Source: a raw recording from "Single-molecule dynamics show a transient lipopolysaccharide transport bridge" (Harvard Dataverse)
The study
The authors film single dye-labelled subunits of the Lpt machine (LptA, B, C, D or E), which carries LPS from the inner to the outer membrane, in bacteria (live Escherichia coli, inferred). The collection compares subunits and conditions, using 0.1 s frames for tracking and 0.5-1.3 s frames for spot lifetimes.

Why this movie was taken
It is one of several uninduced controls (no arabinose) for cells carrying an arabinose-inducible LptC-LptA fusion; induced movies are the comparison. Grey: labelled LptB, the cytoplasmic ATPase of the inner-membrane complex (identity inferred from strain numbers; tag and dye unknown). TIRF lights only the cell side next to the coverslip; cell outlines are not shown. No stimulus during filming. 150 frames, 0.50 s apart, 0 to 74.8 s, the start of a 200 s recording. Spot-rich 30.7 µm crop, 0.080 µm per pixel, lightly smoothed, static background subtracted, fixed contrast, brightest objects saturated, no bleach or drift correction. Spots may vanish by bleaching, blinking or leaving the lit zone; some may be dye on the glass. Brightness and spot counts are not comparable between movies.

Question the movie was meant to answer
Without fusion induction, how do LptB spots behave over time, and how long does each remain visible in one place?

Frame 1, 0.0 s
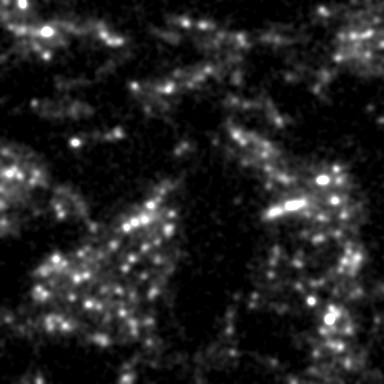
LptB is the cytoplasmic ATPase of the machine that supplies the outer membrane with LPS. From other work, two LptB subunits pair beneath LptF and LptG in the inner membrane. Their ATP hydrolysis drives LPS out of the membrane and onto LptC, then along a periplasmic LptA bridge to LptD and LptE, which insert it into the outer surface. Outer-membrane proteins barely diffuse, so a completed bridge should hold LptB nearly still, whereas an unbridged complex can drift within the inner membrane. Spot persistence is therefore an indirect readout of bridging. Here the LptC-LptA fusion is not induced, giving the baseline, although the background does not say how much native LptC or LptA these cells contain.

At the start, labelled LptB is distributed as many separate, near diffraction-limited spots over a fainter haze, which probably combines moving, out-of-focus and unresolved molecules. The spot-rich patches reach about 10 µm, too broad for one *E. coli*, so they are probably groups of cells. Some spots line up in rows, and one saturated bar about 3 µm long is cell-sized, perhaps a heavily labelled cell. Brighter spots may hold several LptB copies, or be dye on the glass. One frame cannot show which LptB molecules are held in place.

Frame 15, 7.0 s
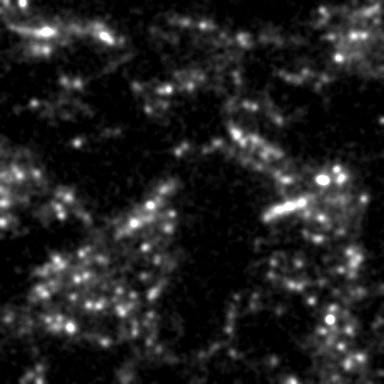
LptB already behaves as two populations without fusion induction: some molecules are held in place while others move or come and go. Several spots and close pairs in the large lower-left cell group keep their positions through 7 s. A freely drifting inner-membrane complex would probably have left or blurred out over that time, so these fit LptB anchored through a bridge, perhaps built from native or leaky LptC and LptA. Immobile dye on the glass would look the same, especially for isolated spots.

Elsewhere, a row of three spots is reduced to one main spot by about 2 s while its neighbour persists, and a faint arc along a nearby cell edge strengthens and then fades. Within the bar-shaped cell the signal redistributes along its length, probably because unbridged LptB is moving. One isolated spot falls to roughly half its brightness between 4 and 5 s and then stays at that level without moving, suggesting loss of one dye among at least two rather than gradual bridge turnover. New spots also appear, so the visible set is being replenished, by arrival, capture or dye recovery.

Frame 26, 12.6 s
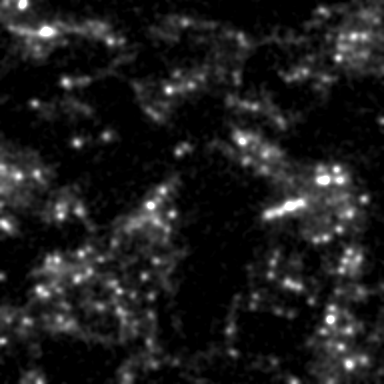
LptB keeps switching between visible and lost at some sites, while other molecules stay put, so the uninduced cells show a broad range of persistence times. In the elongated patch above the large lower-left group, one of two bright LptB spots smears out along the patch at 7.5 s, gathers again at 8.0 s and is only haze from 8.5 s, while its neighbour holds position throughout. Smearing before loss, with the haze still changing shape, suggests LptB released into the inner membrane, although bleaching of one molecule beside mobile ones would look similar. A bright spot at the group's lower edge is lit only from 7.0 to 8.0 s and gives way to a faint smear by 8.5 s. So brief a stop fits mobile LptB pausing, or a dye blinking, better than the end of a long-lived bridge.

Away from the groups, a compact spot emerges at 10.0 s and has travelled about 1 µm by 12.6 s, most of it in the last second, near another that does not move. This is probably an unbridged complex drifting along a cell, next to an anchored molecule or dye on the glass.

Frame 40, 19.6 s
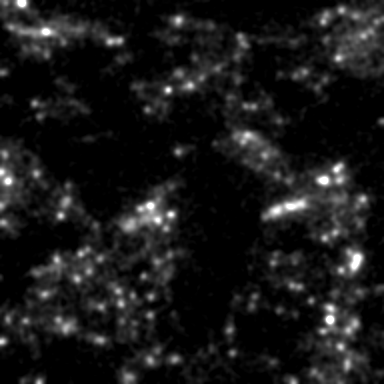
LptB held in place now looks long-lived in some places, with brief stops by mobile molecules around it. In the large lower-left group, a scattered set of spots keeps the same arrangement from 12.6 to 19.6 s, as expected for bridged complexes. In the elongated patch above it, one bright spot never moves, and two new stops begin: one close beside it at about 14 s and one nearer the patch's inner end at about 18.5 s, both still in place at 19.6 s. These could be complexes newly captured on bridges, or recovered dyes. The neighbouring haze gathers into a compact spot at the patch's lower end at 18.6 s and spreads out again within a frame or two, so unbridged LptB probably only paused or crowded there.

In the cell group below the bar-shaped cell, a bright, slightly elongated spot appears at about 18 s and persists to 19.6 s. This could be newly captured LptB, several molecules meeting, or dye recovery.

The stationary member of the isolated pair disappears between 13.6 and 14.6 s, having already lost half its signal earlier. Two abrupt steps at one position fit two dyes bleaching in turn better than release. Its drifting companion flickers on for another 0.5 µm or so along the same narrow strip and fades after about 17 s.

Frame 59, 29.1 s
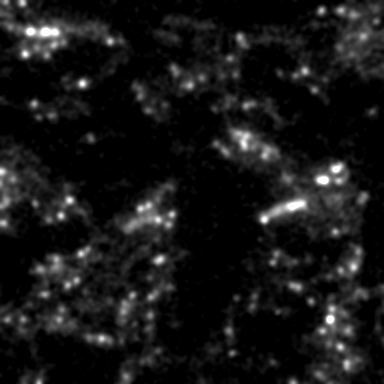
Some long-held LptB signals now end, mostly abruptly, so the uninduced cells contain real stops with a finite visible life. In the elongated patch, the bright spot that had not moved holds through 25.1 s, then drops within a frame to about its neighbours' level, still in place. That stepwise, partial loss suggests one of several dyes bleaching or one LptB leaving. A stationary spot in the group above goes between 26.1 and 27.6 s. Between that group and the elongated patch, an isolated close pair had already lost one member at 17.6 s; the other holds its position until 24.6 s and is gone at 25.1 s. Others persist, including a very bright spot low on the right that could also be dye on glass.

Mobile LptB keeps revisiting places. Signal gathers at one end of the bar-shaped cell at 24.1 s, weakens, and returns by 27.6 s. The elongated spot below that cell is already much weaker by 21.1 s, favouring brief crowding or blinking over stable capture. The isolated strip where a spot drifted earlier lights up again for a single frame at 23.1 s and at 26.6 s. Near the upper-left cells, two spots appear at about 23 s and hold to 29.1 s, and a third joins at 28.6 s; these are perhaps fresh captures or dye recovery.

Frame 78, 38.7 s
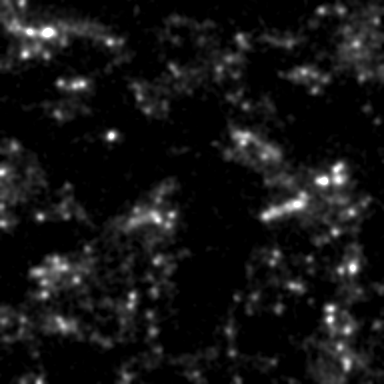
LptB in the large lower-left group now shows its two behaviours side by side. Several molecules hold position for all 9.6 s, consistent with anchoring, while bright signal appears at the group's lower part at 30.6 s, its outer edge at 32.1 s and higher up at 35.6 s. These brightenings last only a second or two, probably mobile LptB pausing or crowding, though separate dyes blinking would look similar and no continuous track links them. The signal that lights up just below the outer edge at 34.1 s behaves differently: after its brightest frame it stays lit in the same place to 38.7 s, as a newly captured complex would. A close pair at the group's upper margin holds through 37.1 s, then loses one member by 38.2 s, in keeping with single-dye loss or release. In the elongated patch, the spot that had dropped to a lower level goes out completely at 29.6 s, a second step at the same place.

The two spots near the upper-left cells that appeared at about 23 s are still there at 38.7 s while neighbours come and go, which strengthens the case for capture, though not against recovered dyes. A spot emerges by 34.6 s in the isolated strip where LptB had drifted earlier, and is much brighter by 38.7 s. Its return to that strip favours LptB gathering in a sparsely labelled cell over dye landing at random on the glass.

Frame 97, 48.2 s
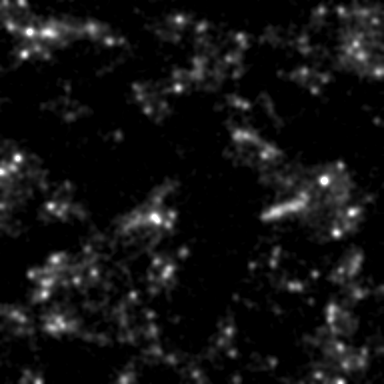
LptB in these uninduced cells keeps gaining new long stops as older ones end, so lost stops are partly replaced, and one arrival can be followed almost frame by frame. In the elongated patch, a mobile spot comes along the arc at 39.7 and 40.2 s, settles by 40.7 s about 0.4 µm from a spot that has not moved, and then keeps that place to 48.2 s. Visible arrival followed by a lasting halt is what capture of an inner-membrane complex on a bridge should look like, and dye recovery in an already anchored complex would not give the approach. In the large lower-left group, a spot appears by 40.2 s beside one that never moves, and both hold to 48.2 s, but without a visible arrival, so dye recovery is possible there. One of the stops near the upper-left cells ends at 39.7 s after about 16 s, while its neighbour stays.

In the cell group just above the bar-shaped cell, three bright spots become mainly one by 44 s; haze remains where the others were, so release into the membrane and bleaching both fit. The survivor itself dims by about a third from 44.2 to 46.2 s and recovers in place, so one of its dyes probably blinked.

The bright spot in the isolated strip is gone from 40.7 s, in one step and with no track out of the strip, which fits bleaching at least as well as departure.

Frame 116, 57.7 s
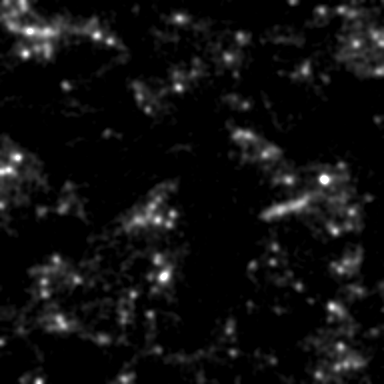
LptB that had been held in place now shows one ending that looks like release rather than dye loss. In the elongated patch, the spot that settled at 40.7 s holds through 49.2 s, then moves off: from 49.7 to 52.7 s it is seen in every frame, shifting by up to about 0.5 µm each half second along the arc and back, and it is gone at 53.2 s. Its neighbour 0.4 µm away never moves. Arrival, a halt of about 8.5 s and departure fit an inner-membrane complex caught on a bridge and let go again, while the neighbour stays anchored, although a mobile molecule passing just as the held dye bleached would look alike.

The small group above the large lower-left one gives a weaker case. A spot there holds through 51.2 s, dims and is gone at 52.2 s; a spot 0.8 µm away is lit at 53.2 s only, and another more than 1 µm farther appears at 54.7 s, with empty frames between them. Other spots moved nearby while the first was still held, so these were probably different molecules.

At the large group's right margin, an elongated signal present since about 44 s tightens into an intense spot by 57.7 s, suggesting several LptB crowding. Meanwhile the group's inner left column of spots barely moves. Low on the right, one site dims at 53.2 s and brightens again by 54.7 s, so blinking or revisiting could split one stop into two.

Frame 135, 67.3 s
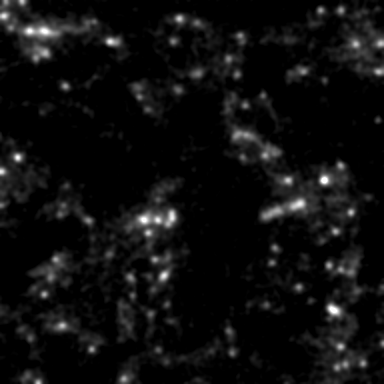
LptB in the elongated patch gains another stop. After a one-second visit close to that place at 58.2 s, diffuse signal through 60.7 s gives way to a bright spot by 61.7 s, which stays put to 67.3 s beside a neighbour that never moves. An inner-membrane complex caught on a bridge would explain this, though dye recovery remains possible and the observed hold is only about 5.5 s.

At the large lower-left group's right margin, the signal that tightened by 57.7 s also holds position, though dimmer. That makes it more than a passing crowd and favours anchored LptB with transient company. In the same group's inner left column, the lower spot persists while the upper one, held since 34.1 s, is lost between 61.2 and 61.7 s. Another spot lies about 1 µm beside the survivor at 65.8 s and is gone by 67.3 s, probably a mobile visitor. Near the upper-left cells, the remaining stop that began at about 23 s goes out between 63.3 and 64.8 s, after about 40 s in one place.

The very bright, stationary LptB spot just above the bar-shaped cell falls to roughly half from 61.7 to 62.8 s and is back to full by 63.3 s, as it also did near 45 s, while spots around it stay lit. It never disappears, so one or more of its dyes probably blinked while another stayed on. A weaker site blinking in this way would have one long hold counted as two shorter ones.

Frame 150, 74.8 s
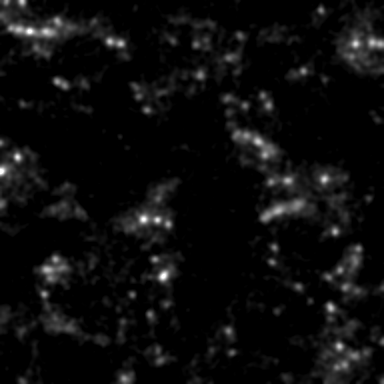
LptB ends this stretch as it began, with long-held molecules beside others that move, so the uninduced baseline shows a range of lifetimes rather than a single one. Several long stops end here, each at its own moment. Next to the bar-shaped cell one spot held for about 34 s goes out at 69.8 s and another, lit for about 31 s, at 72.8 s. At the tip of the elongated patch, a site occupied since the start, and joined by a second spot from about 66.8 s, goes dark in steps between 73.3 and 74.8 s. Separate, abrupt endings fit single dyes bleaching or single complexes leaving, not a shared change in focus. Inside the patch two spots still hold, and at the large lower-left group's right margin the site lit since about 44 s is still occupied, now for about 31 s.

The very bright spot just above the bar-shaped cell drops sharply between 69.3 and 69.8 s, then stays dimmer without moving, at about the level it had during its earlier brief dips. This fits one of several dyes bleaching or staying dark, or one LptB leaving a still-anchored cluster. Low on the right, a bright spot trails into a curve about 1.5 µm long at 69.8 s and is compact again by 71.3 s, probably mobile LptB passing a held site.

Signal in the bar-shaped cell shifts from one end to the other between 68.3 and 73.3 s, so much of its LptB is probably unbridged. Visible lifetimes alone cannot separate bridge loss from dye loss.

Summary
LptB is the ATPase that powers LPS extraction from the inner membrane. From other work, LptC and an LptA bridge connect its complex to LptD/E in the nearly immobile outer membrane, so LptB held in place is an indirect sign of bridging. A precedent is TolA, an inner-membrane protein whose diffusion slows to outer-membrane values when colicin links it to the outer membrane (PMC5852019). Without fusion induction, LptB showed both behaviours from the start: stationary spots beside drifting spots and shifting haze. Some stops were brief, as in the large lower-left group at 30.6–35.6 s. Others lasted much longer: two spots near the upper-left cells ran from about 23 to 63.5 s and from 28.6 s to the end. New stops formed throughout, for example at about 18.5, 34.1, 40.7 and 61.7 s, as others ended. Most losses were abrupt. The clearest bound episode was in the elongated patch, where a mobile spot arrived at 40.2 s, halted from 40.7 to 49.2 s and then moved off again. LptB in the bar-shaped cell kept redistributing. The large lower-left group lost about 70% of its signal and roughly a third of its spots, probably mainly through uncorrected bleaching, so replacement did not keep pace with loss.

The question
The movie answers partly. Uninduced LptB is mixed. Of about 150 spots resolved in the first frame, at least 65 keep their place for 10 s, 33 for 30 s and 12 for the whole 75 s, allowing half-second gaps; many other spots last a second or less. In the elongated patch, one site stays lit from about 18.5 to 74.8 s, a hold of at least 56 s, while the stop beside it lasted about 8.5 s and ended in movement. The site just above the bar-shaped cell is occupied from 0 to 74.8 s, with partial dips near 45 and 62 s and a lasting dimming from 69.8 s. Two other uninduced recordings show the same mix, including spots held for 75 s. These are visible lifetimes, not bridge lifetimes. Bleaching shortens them, blinking splits them, and exchange or several dyes at one site can lengthen them. Glass-bound dye may contribute, and holds present at the start or end are cut off. The frames give no bridge lifetime and no induction effect.

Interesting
1. LptB may return to the same sites. In the elongated patch, a spot that settles at 61.7 s and stays to 74.8 s lies within 0.2 µm of one in the row at 0 s and of one seen at about 31–32 s, with haze or other spots between. An outer-membrane LptD/E–LptA remnant might recapture complexes. Confidence is low, since the patch is small and blinking or chance would look alike. Two-colour imaging of LptD and LptB, with fixed-cell blinking controls, would test it.

2. The haze fades faster than the held spots. Across the field the smooth signal falls by about three-quarters, the compact signal by less than half. Mobile LptB may bleach as one shared pool while anchored sites are refilled by capture. Confidence is low, because the haze also includes out-of-focus light and perhaps cell autofluorescence, and faint haze is lost at the display floor. Unlabelled cells and varied laser power would test it.

3. The bar-shaped cell may contain more LptB than its bridges can hold. Its signal is unusually dense and keeps redistributing. Confidence is low, because overlapping molecules hide anchored ones and unequal labelling is possible. Cell outlines, total LptB measurements and sparse labelling, compared with the bound fraction cell by cell, would test it.

